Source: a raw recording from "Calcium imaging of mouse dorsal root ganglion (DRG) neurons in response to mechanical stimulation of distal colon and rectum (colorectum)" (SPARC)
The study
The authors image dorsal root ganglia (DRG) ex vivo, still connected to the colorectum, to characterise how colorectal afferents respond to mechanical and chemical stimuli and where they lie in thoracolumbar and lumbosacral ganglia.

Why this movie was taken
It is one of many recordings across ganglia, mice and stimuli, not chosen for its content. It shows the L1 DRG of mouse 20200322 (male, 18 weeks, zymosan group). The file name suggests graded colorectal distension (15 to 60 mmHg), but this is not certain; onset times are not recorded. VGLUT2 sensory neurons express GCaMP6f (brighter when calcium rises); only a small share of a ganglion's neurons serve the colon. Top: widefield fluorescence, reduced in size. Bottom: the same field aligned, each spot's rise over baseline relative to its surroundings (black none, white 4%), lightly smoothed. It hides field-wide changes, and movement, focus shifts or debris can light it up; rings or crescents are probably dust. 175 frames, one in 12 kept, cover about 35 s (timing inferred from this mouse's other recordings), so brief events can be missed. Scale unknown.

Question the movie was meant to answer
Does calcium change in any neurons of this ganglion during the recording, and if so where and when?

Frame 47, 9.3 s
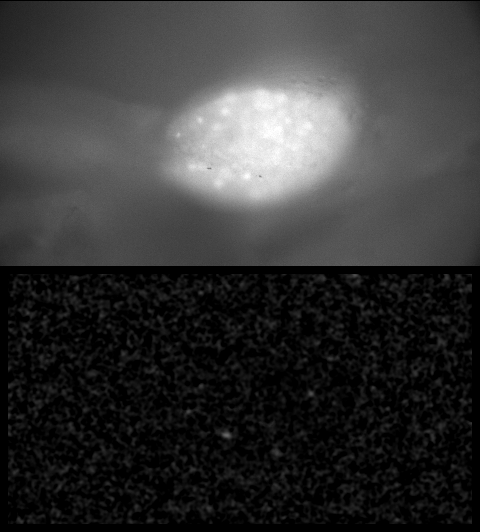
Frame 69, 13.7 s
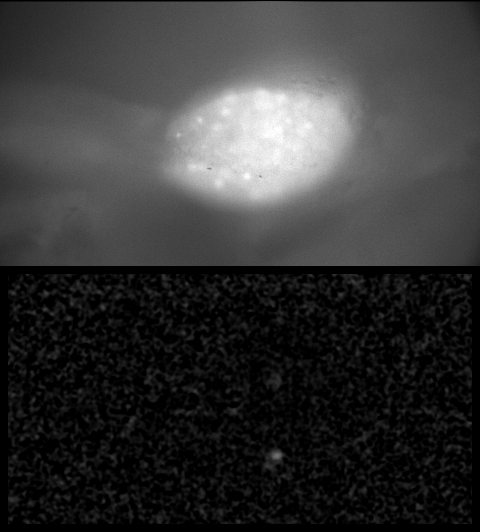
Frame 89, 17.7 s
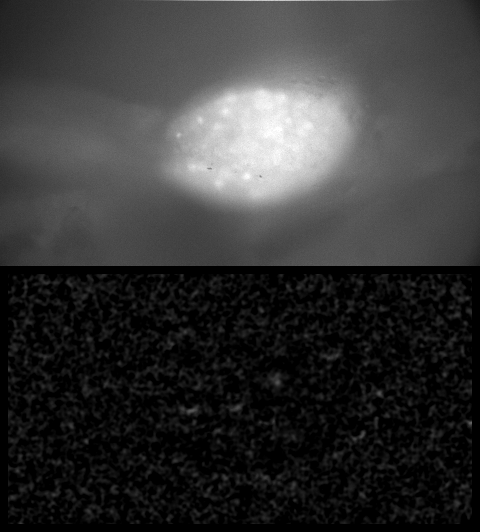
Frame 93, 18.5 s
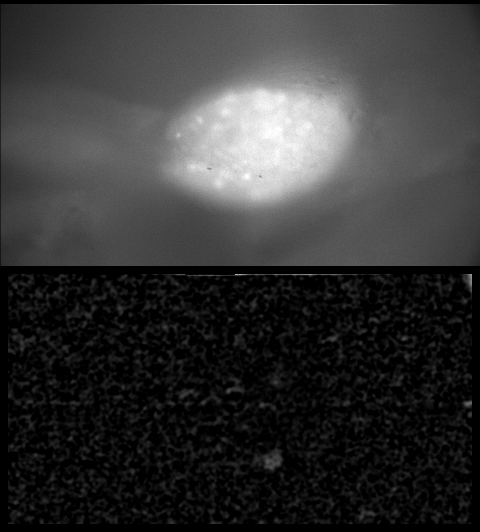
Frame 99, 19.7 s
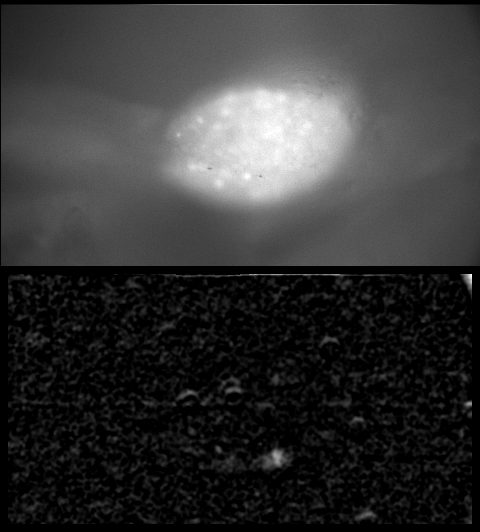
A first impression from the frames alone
One neuron answers all four pulls, and its response lengthens from brief to sustained as the pull grows. Frames: the compact soma rises within a few tenths of a second of each pull (near 6, 12.2, 18.4 and 24.9 s). It decays within about 2 s while the first pull holds, fires for about 4 s at the third, and stays near the top of the scale for about 3 s at the fourth. It falls before the tissue relaxes at the first, third and fourth pulls. Signal can move both up and down at nearly constant displacement, so movement alone does not make it. Inference: a low-threshold mechanosensitive afferent whose adaptation slows as stimulus strength rises, so intensity would be coded by duration as well as by peak. The sharp-onset response is confined to very few cells among many bright VGLUT2 somata. Pressure is not recorded, and zymosan sensitisation cannot be judged without controls.

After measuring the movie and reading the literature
One gut-sensing neuron fires through all four stretches
One sensory neuron in a mouse spinal ganglion lit up at 4 of 4 tissue pulls, probably caused by gut inflation, with a short burst at the first and firing through most of the strongest, but one unrepeated series cannot show that it codes strength by duration.

What could not be tested comes first: no repeat of the distension series in this cell, no random or descending order, no pressure log and no non-zymosan control were available. Every statement about duration coding rests on 1 cell and 4 pulls.

The neuron itself is seen clearly. A soma about 8 px across, indistinguishable at rest, brightens at 4 of 4 tissue pulls. With image gradients, blur and background fitted out, its peaks are 6.4, 3.3, 4.9 and 7.7%; 0 of 213 other positions respond at all four. It changes while displacement is constant. The processed panel nearly clips at pull 4 and adds glow from a defocused neighbour, but the measurements use the top panel and the half-peak order survives unmixing. Keeping one frame in 12 can merge or miss single transients, so the plateau's fine structure is uncertain and spikes were not counted; reduction cannot invent a pull-locked spot.

The lengthening is only partly confirmed. Half-peak width grows 1.2, 1.4, 2.2, 3.4 s, yet at fixed thresholds the second pull is the shortest, and its drive is the smallest. Ordered half-widths also occur at 36 of 213 inactive positions. With motion regressed, 2 of 5 L6 spots show the order and 3 do not; without it a different pair does. The fall before release at the fourth pull is just the end of one transient.

The cause of the widening is untested. The papers say transients summate above 0.5 Hz, so stronger firing is the simplest account. But simulated random firing with fixed adaptation gave this order in only 3-6% of runs, which counts somewhat against that account. History, tissue creep and real slowing of adaptation remain open.

The same position reaches 16.6% in the shear movie from the same plane. If file names describe the stimuli correctly, it fits the paper's muscular-mucosal class rather than simply 'low-threshold'. Late shear transients do not coincide with residual tissue pulses beyond chance (0 of 10 on the same frame), although a lagged relation is possible. In the other focal plane it is absent under both stimuli; injected signals would survive 8 px of extra blur but not 12, so out of plane is likelier than failure to repeat.

The nearest known work is PMC6513768, with the same method and class. What is left is a step-by-step description of one L1 cell: ordinary, and of low interest until repeated.

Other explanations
1. Motion, focus or dust artefact, 0.03-0.05. Gradient and blur regressors barely change the trace; 0 of 213 other positions do this; dust crescents look different.
2. Adaptation truly slows as stimulus grows, 0.15. For: half-width and late/early ratio ordered in 4 of 4 pulls; fixed-adaptation simulation rarely gives it (3-6%). Against: fixed-threshold duration and drive dip at pull 2; 17% of inactive positions show the order by chance; only 2 of 5 L6 spots agree.
3. Order and history effects or tissue creep during longer pulls, about 0.3, may coexist. For: first response exceeds the second; displacement creeps during pulls 2-4. Cannot be tested with one ascending series.
4. Rate scaling plus calcium summation with unchanged adaptation, about 0.4. For: papers state that transients summate above 0.5 Hz. Against: the simulation above.
5. Wider neighbour creates the lengthening, 0.1. It overlaps, but unmixing keeps the order.
6. Response not reproducible: Lyr2 distension gives -0.17% at pull 4. Injected copies of the signal are recovered up to 8 px extra blur (correlation 0.69), not at 12 px (0.18). Absence under both stimuli in Lyr2 favours out of plane; failure to repeat is not excluded.
7. Zymosan effect: not testable, all offered movies are zymosan.

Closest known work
Nearest: PMC6513768 (opened). Same method, 15-60 mmHg 5-s distension plus shear, 791 afferents, 18.4% of L6 afferents muscular-mucosal; Fig 3B/C captions describe graded distension and shear traces; states that transients summate above 0.5 Hz. Differs: L5-S1, no duration-per-step analysis in the passages read.
PMC7991386 (opened): same setup including L1-L2 and the same class; no duration-per-step analysis in the parts read.
PMC3791392 (opened, search passages): maintained stretch gives maintained calcium discharge in mouse rectal afferent endings; one stretch level, endings not somata.
PMC13254814 (opened, search passages): bladder afferents under graded pressure; no matching adaptation result found.
Left as new: only a step-by-step duration description of one L1 cell.

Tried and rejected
Core/ring trace, then template fit with gradient and blur regressors: same shape. Null positions reject a field-wide cause of the response, but show that ordered half-widths alone are common (36 of 213). Search for the soma in Lyr2 with registration and injected positives: not found; the (185,281) spot in Lyr2 shear maps 7-8 px away and is treated as another cell. Lyr1 and Lyr2 as simultaneous planes of one run: rejected, displacement size and onset differ. Exact spike counts: rejected, the 5 Hz sampling aliases them. My earlier statement that denser firing necessarily widens the response: withdrawn after the simulation.

